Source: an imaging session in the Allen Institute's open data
# Ten cells that listen to the neighbourhood: a likely feedback circuit in mouse motor cortex

When a small spot of motor cortex in this mouse was made to fire, hardly any cell beyond its immediate neighbours fired with it. Ten of 445 active cells were the exception. They typically answered to most of the spots around them, some from nearly 400 µm away, and about 50 ms later than the cells under the light. Averaged over spots, about a third of the other cells grew briefly quieter at the same time.

I call these ten cells listeners. They behave like somatostatin interneurons, a class of inhibitory cell, although no marker confirms this. The session was meant to study how a mouse learns to control a single neuron, but showed no clear learning. It gives instead a view of one local circuit during stimulation, at rest and during behaviour.

## The system and the experiment

In layer 2/3 of cortex, excitatory pyramidal cells contact one another and several kinds of inhibitory interneuron. Whether a burst of firing spreads or is contained depends on which of those partners it brings to threshold.

The mouse was a ten-month-old female in her 22nd session of the task. One plane of primary motor cortex, 170 µm deep, was imaged 58 times a second. The light-gated channel ChRmine was genetically directed to excitatory cells of the Vglut2 lineage, while a virus supplied a calcium indicator to neurons of any type. Inhibitory cells should therefore be visible but insensitive to the stimulating light. Responses are given as percentage changes in a cell's resting fluorescence. Distances assume cell bodies about 13 µm across; the scale recorded with the session would double them all.

A laser stimulated one cell-sized site at a time, for 92 ms every 1.1 s, in a block before the task and another after it. Forty-seven sites gave usable data, with about 32 repeats each. The targeted cell brightened by a median of 115%. About a fifth of cells 10–30 µm away also responded, so a site is best thought of as a small cluster.

In the 18-minute task, the fluorescence of one "conditioned neuron" moved a water spout towards the mouth. Thirteen steps within ten seconds brought water within reach. Several minutes of spontaneous activity were recorded on either side of the task, with no record of the mouse's movements.

## What a burst of local firing does

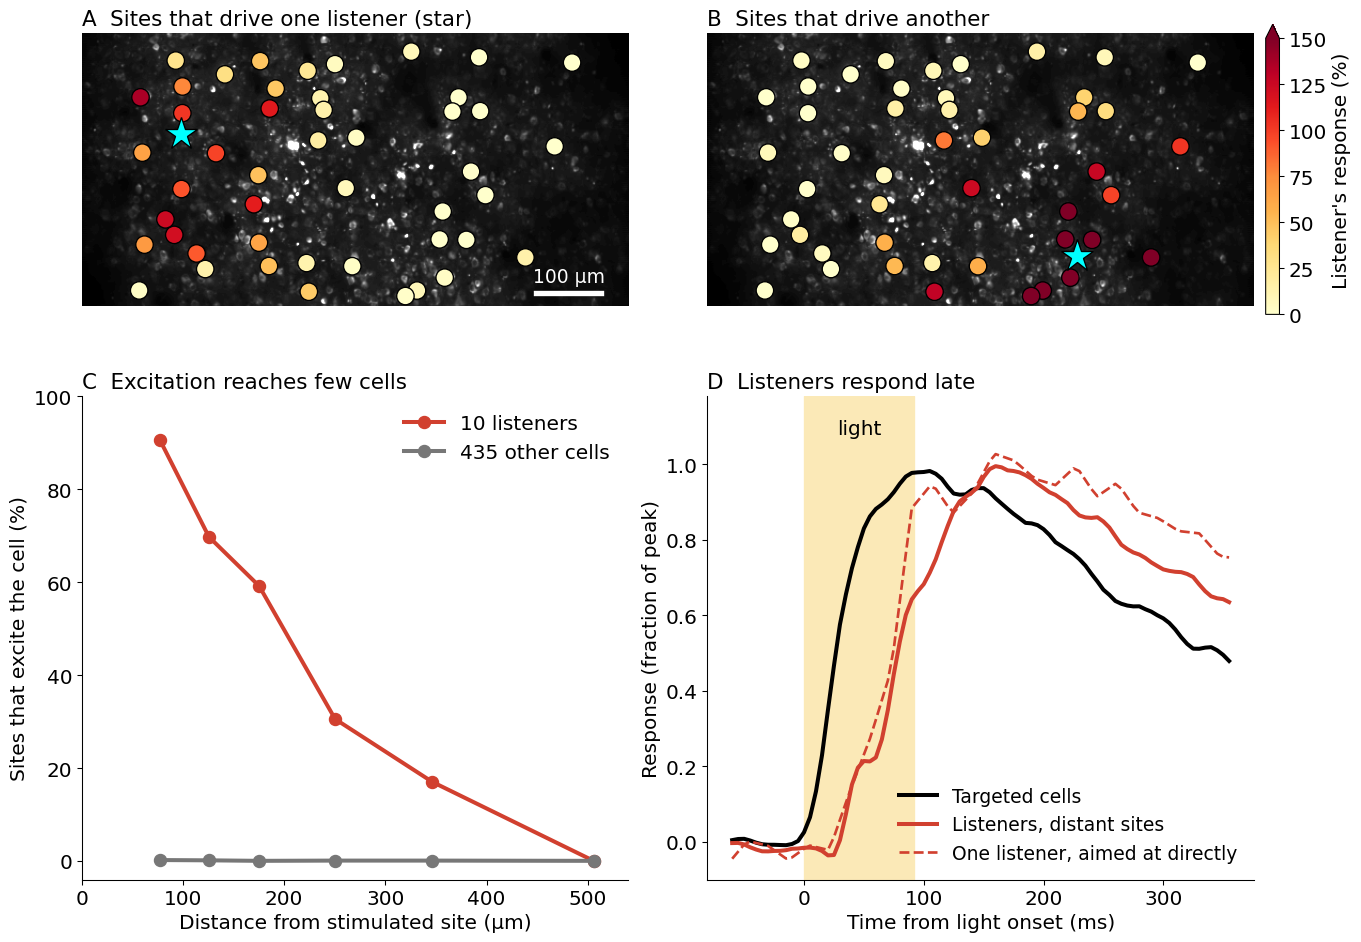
*A, B: Each dot is a stimulated site, coloured by the response of the starred cell. C: Share of sites that excited a cell. D: Time course of strong responses.*

**1. Two percent of the cells receive nearly nine-tenths of the detectable excitation.** Among 20,382 pairings of a site with a cell more than 50 µm away, only 155 showed reliable excitation; shuffled data gave 5 to 11. Of these, 137 fell on the ten listeners, defined as cells that answered to at least five sites; the most responsive answered to 23. The same eight cells led the ranking in the two stimulation blocks taken separately. The last two were borderline, and about ten further cells were weakly excited on average, so the class has no sharp edge.

Between 50 and 200 µm, listeners responded to 71% of sites, ranging from about a third to all of them, and other cells to 0.1%. A listener's chance of responding fell from 91% at 50–100 µm to 31% at 200–300 µm, and to zero beyond 400 µm. The responses were large, with a median of 46% and a maximum of 177%, so the strongest exceeded that of a typical cell under the laser. The tissue immediately around the listeners did not brighten. Forty-four of the 47 sites recruited at least one listener, and the typical site recruited three.

The likely basis is convergence, with each listener collecting synapses from a large share of the pyramidal cells around it. The silence of the other cells does not mean that they are unconnected. Calcium imaging reports spikes, and input that stays below threshold is invisible.

**2. Listeners respond late, as if their input had to build up.** Strongly driven target cells reached half their peak 28 ms after the light came on. Close neighbours caught by the same light took 31 ms. Listeners took 79 ms, measured in the six with the largest responses, and peaked after the light had gone off.

A duller explanation is that listeners are very light-sensitive cells whose dendrites catch the beam. One listener happened to be a target itself, which offers a test. With the laser aimed at its cell body it still took 74 ms, the slowest of 28 strong target responses. It seems to have been driven through its neighbours even then. Slow calcium handling could add to the lag, but would not explain why only these cells respond from so far away.

Other work supplies a mechanism. Synapses from pyramidal cells onto Martinotti cells, a type of somatostatin interneuron, strengthen with each spike in a burst, so these cells fire after a delay. In slices of rat layer 5, pyramidal cells contacted 43% of the Martinotti cells tested but only 14% of other pyramidal cells. Bursts in just four pyramidal cells were enough to inhibit all their neighbours (Berger and colleagues, 2010, PLoS Biology). This delayed inhibition also occurs in layer 2/3 of mice and humans (Obermayer and colleagues, 2018, Nature Communications). My reading is that the listeners are such cells.

These are not demonstrated one-to-one connections. At four sites no imaged cell within 30 µm reliably brightened by more than 25%, yet three of these sites recruited listeners. The light probably also fired cells above or below the plane.

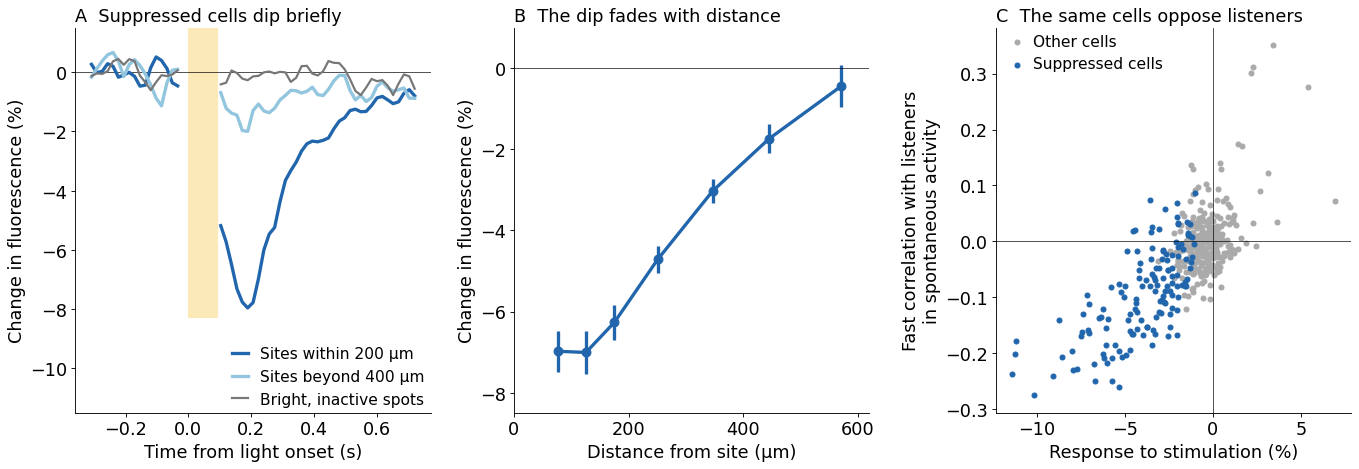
*A, B: Cells identified as suppressed before the task, measured after it. The shaded band marks the light. C: Each dot is one cell, with listeners omitted.*

**3. For a third of the cells, nearby firing means a brief suppression.** Averaged over sites, stimulation reliably dimmed 141 cells, or 32%. Of 111 cells that qualified in the first block alone, 97% dipped again in the second. There the dip averaged 6.6% for sites within 200 µm and 1.2% for sites beyond 400 µm. It was deepest about 0.19 s after light onset and had mostly gone by half a second. Suppression thus covered about the same territory as the recruitment of listeners.

A detector recovering from the flash would dim everything, but bright, inactive spots in the tissue changed by less than 0.5%. A startle response to the equipment should not depend on where the light landed, yet 97% of suppressed cells tended to dip more for nearer sites.

Sites that drove listeners more strongly than their distance predicted also caused deeper suppression (rank correlation −0.56). This held after allowing for the size of the target's response and of the flash (−0.51). Listeners are therefore plausible agents of the suppression, although unseen interneurons recruited alongside them could contribute.

Suppression appeared in 42% of cells with continuously fluctuating activity and in only 12% of those that fired rare, large bursts. A silent cell cannot visibly become quieter, so inhibition probably reaches more cells than it appears to. My guess is that many of the steadily active cells are themselves interneurons of other classes, which somatostatin cells are known to inhibit.

## The same circuit without the laser

**4. Listeners act as one group, and oppose the same cells spontaneously.** The listeners were picked only by their response to light, yet at rest they rose and fell together. Their mean correlation with one another was 0.40, against 0.04 for all pairs of cells and 0.09 for cells with equally clear signals. None of 2,000 such comparison groups was as coherent. Listeners more than 300 µm apart were still correlated at 0.39, so they are not fragments of one cell. They stayed coherent during the task (0.36). Among other cells, correlations fell only from 0.040 for close neighbours to 0.033 beyond 400 µm.

At rest the listeners' unity came mainly from about 15 bouts of activity, each lasting several seconds; during the quieter half of the time their correlation was only 0.13. Cells that joined these bouts tended to be those that brightened at licking (rank correlation 0.66), so the mouse was probably moving or aroused. Removing the field's average activity still left the listeners correlated at about 0.3. They may pool a particular subset of neighbours, or share an input from elsewhere.

Their relation to the suppressed cells depended on timescale. Over several seconds at rest the listeners waxed and waned with them (correlation +0.71), as with the rest of the field. In fluctuations lasting about a second or less the two groups moved in opposite directions, with a correlation of −0.37 at rest and −0.35 during the task. Chance values stayed within about ±0.11.

The match held cell by cell. The more a cell was suppressed by stimulation, the more it opposed the listeners spontaneously (rank correlation 0.60 across 435 cells). Allowing for tissue movement and background fluorescence changed this little (0.58). The laser therefore seems to engage a pathway that the cortex uses by itself, in which a shared slow drive lifts both groups while fast inhibition pushes them apart. Because the opposition was almost simultaneous, these data cannot exclude inhibition running in both directions.

## The circuit during the task

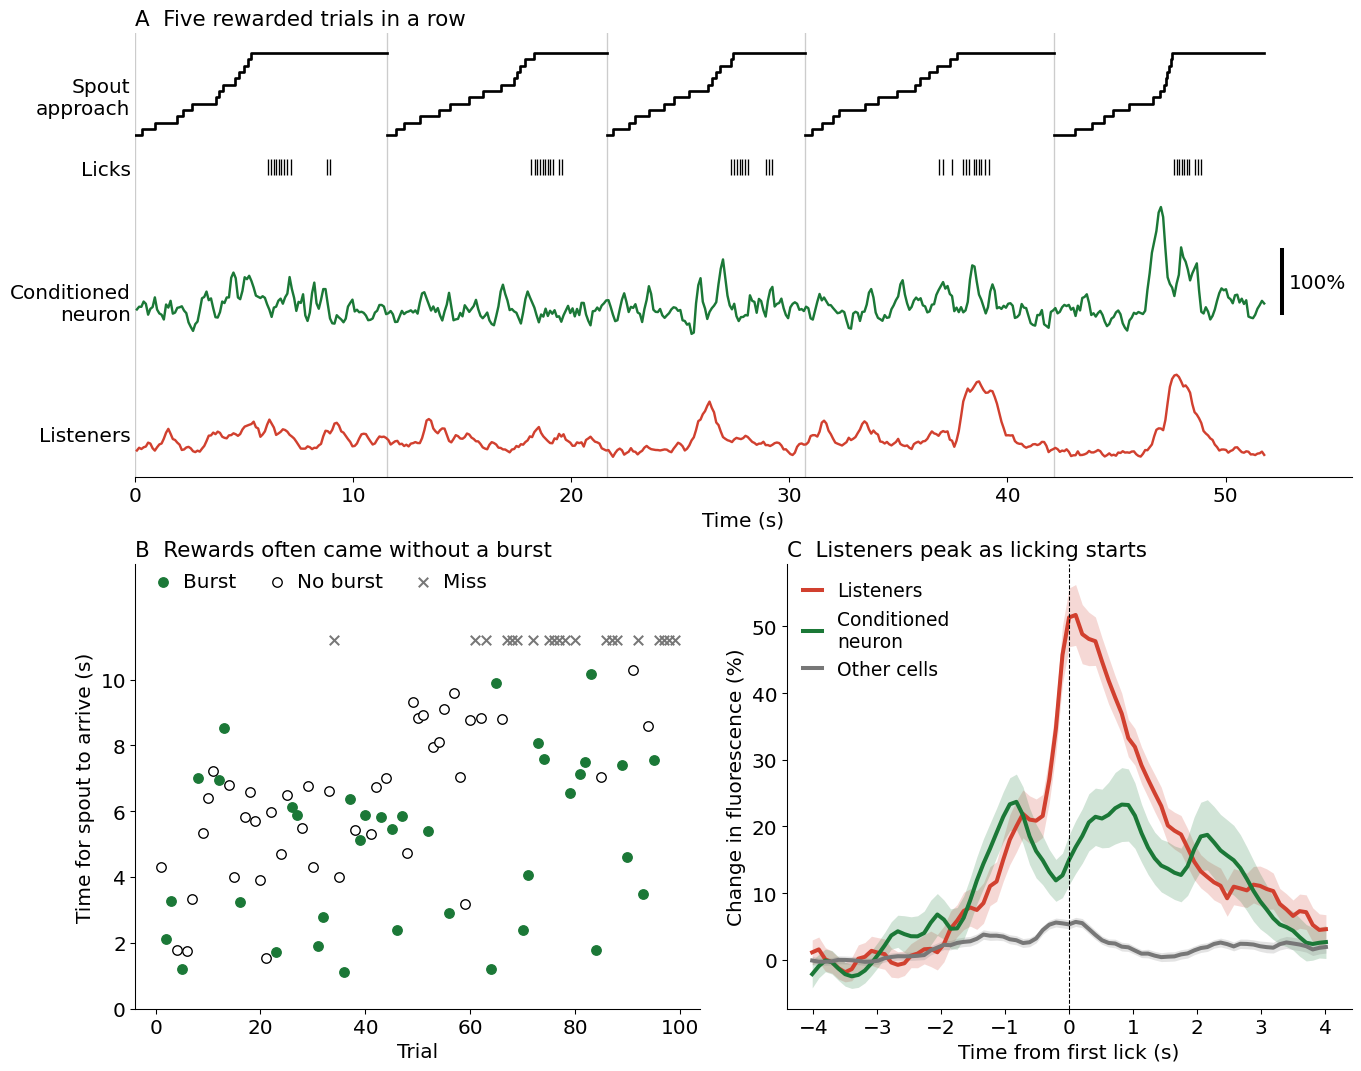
*A: The spout advances even when the conditioned neuron is near baseline. B: Trials with and without a clear burst from that neuron during the approach. C: Averages over the 79 rewarded trials.*

**5. The conditioned neuron showed no clear learning, and about half the rewards came without a burst.** The neuron did influence the spout. Its activity predicted the steps better than any other cell's, leading them by about 0.7 s. Of 38 trials in which it gave a clear burst, meaning a rise of at least 65%, 37 were rewarded.

But the spout also crept forward while the cell was near baseline. Of 79 rewards, 42 arrived with no clear burst beforehand, or 29 to 48 with looser or stricter definitions. The experimenter noted having to raise the activity threshold because noise was earning rewards. Small, unresolved spikes may also have contributed to the creep.

Success fell from 33 to 30 to 16 rewards across the three thirds of the task. The neuron burst on 12, 12 and 14 trials in those thirds, but later trials ran longer, and its overall rate slipped from about six bursts a minute to four. The larger change was in the creep, which slowed from 2.5 to 1.5 to 0.9 steps a second, when 1.3 was needed. The same near-baseline fluorescence moved the spout about half as fast late as early, so the raised threshold is the likely main cause.

The neuron burst 3.1 times a minute before the task, 4.6 times during it and 4.4 times afterwards. Its rise from rest to task ranked only at the 60th percentile of cells. Its activity before reward showed no significant growth over the first 40 rewards or so, although its slight trend exceeded that of 87% of cells. By contrast, mice in this kind of task have been reported to roughly double the conditioned neuron's activity within 40 trials (Daie and colleagues, 2026, bioRxiv preprint).

Much of the neuron's firing seemed to follow the spout's progress. Its first burst of a trial came at about twice the rate once the spout was past halfway, though this rests on fewer than 40 bursts and cannot be separated from elapsed time. Of its 82 bursts during the task, 45 came after the outcome was already decided. My guess is that the cell belonged to a pattern for preparing to drink, and that free rewards gave the mouse little reason to change that pattern.

**6. The field responds to the approach of drinking, and the listeners are among its strongest responders.** Only a handful of cells changed reliably at the start of a trial. Around the first lick, 193 brightened and 87 dimmed. These counts are upper limits, because licking also moves the brain: small bright specks in the tissue changed by about 10% on average, in either direction, and a few by 30% or more. Discounting everything that varied with the specks left about 100 cells brightening and 60 dimming.

All ten listeners brightened, by 44% on average against 5% for other cells and 0.5% for the tissue around them. About two-thirds of their response survived the same discounting. Nine ranked among the 48 most strongly activated cells. They began to rise about 1.5 s before the tongue touched the spout, climbed steeply in the last 0.3 s and peaked at contact. Water was not the trigger, since they were already fully active at the first lick on 13 trials in which licking began well before it came. Nor did they need a burst from the conditioned neuron, responding by 39% without one and 50% with one.

They were not a simple lick signal either. The middle half of trials spanned 17% to 68%, and some bouts of licking barely moved them. They may follow nearby pyramidal cells as the mouse prepares to move, or a wider arousal signal. In another study, somatostatin cells in motor cortex fired around lever presses, more weakly and variably in layer 2/3 than in the deep layers (Lee and colleagues, 2026, Nature Communications).

The cells suppressed by the laser did not dim as a group at licking. They brightened by 4%, much like other cells, and a cell's suppression did not predict its response (rank correlation 0.05). Other inputs presumably outweigh any inhibition from the listeners.

Cells that brightened and dimmed were intermingled, and 94% kept their sign between halves of the task, though tissue movement would give the same pattern. Response sizes correlated at 0.71 between halves against 0.91 between alternate trials, a change that may partly reflect drifting focus.

## What stayed the same

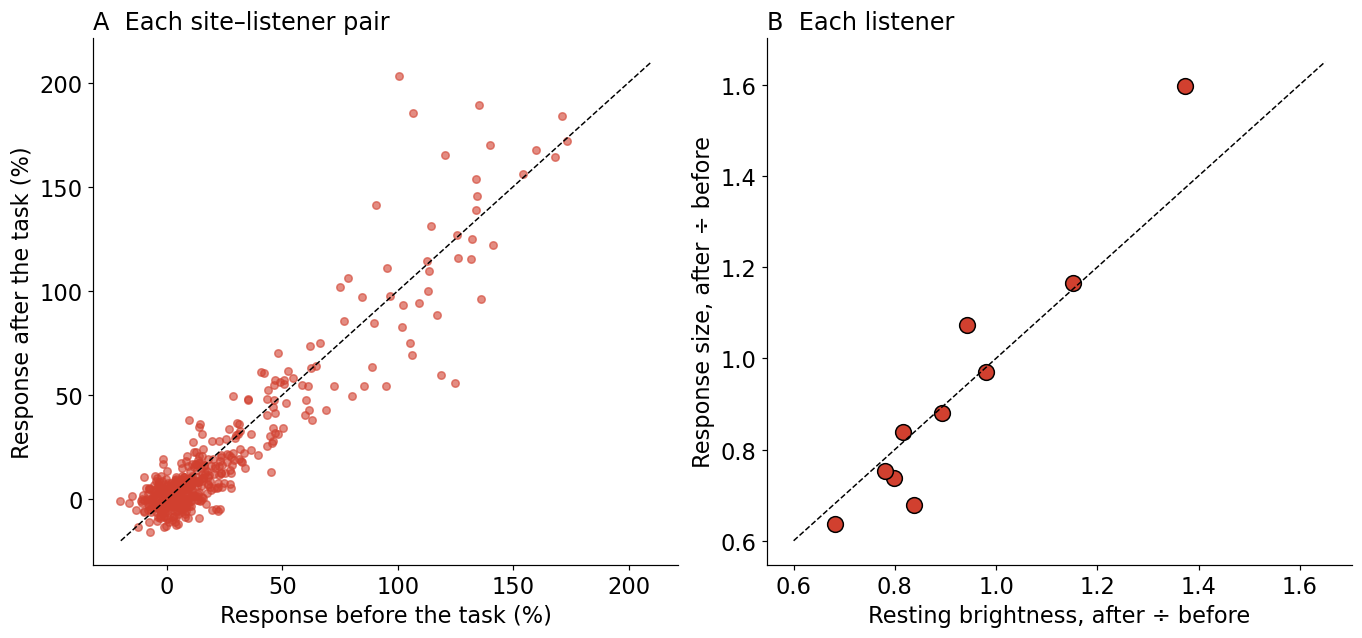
*A: Listeners' responses to distant sites in the two stimulation blocks. B: Changes in response size follow changes in resting brightness. Dashed lines mark equality.*

**7. Each listener keeps its own pattern of inputs across the task.** Across 453 pairings of site and listener, responses before and after the task correlated at 0.93. The correlation was still 0.85 once the effect of distance was removed, and 0.78 after also allowing for some sites being more potent than others. Each listener thus had particular strong and weak sites, as specific wiring would produce. The mean response to effective sites was 61% before and 59% after.

Individual listeners did appear to change, ending between 0.64 and 1.60 times their starting response. That could pass for plasticity. But each cell's change closely followed the change in its resting brightness (correlation 0.97), as expected if cells drifted into or out of focus. With this scaling removed, no repeatable site-specific change remained. The preprint cited above reports altered connections after successful learning. Stability in a session with little learning does not contradict it, and the conditioned neuron itself was never stimulated.

Listeners also showed no fatigue from one pulse to the next. A listener driven 1.1 s earlier gave 99% of its usual response, against 100% otherwise. Successive pulses always went to different sites, so this does not show how quickly individual synapses recover. Responses were of normal size even in the quietest quarter of moments, so they did not require an already active cortex. In the most active tenth they were about a fifth smaller.

## What this adds up to

In this one plane of one mouse, local firing excited a few cells strongly and late, and suppressed many others over several hundred micrometres. The same two groups opposed each other from moment to moment without any stimulation, and the excited group was strongly engaged as the mouse began to drink. Other work makes feedback inhibition through somatostatin cells the most likely explanation. Proof would require labelling the listeners and showing that silencing them removes the suppression.

One further guess follows for the task. If a mouse tries to drive its conditioned neuron by raising activity throughout the neighbourhood, it should also recruit the listeners. That brake may be one reason why successful learning in this task is reported to involve only a few cells.

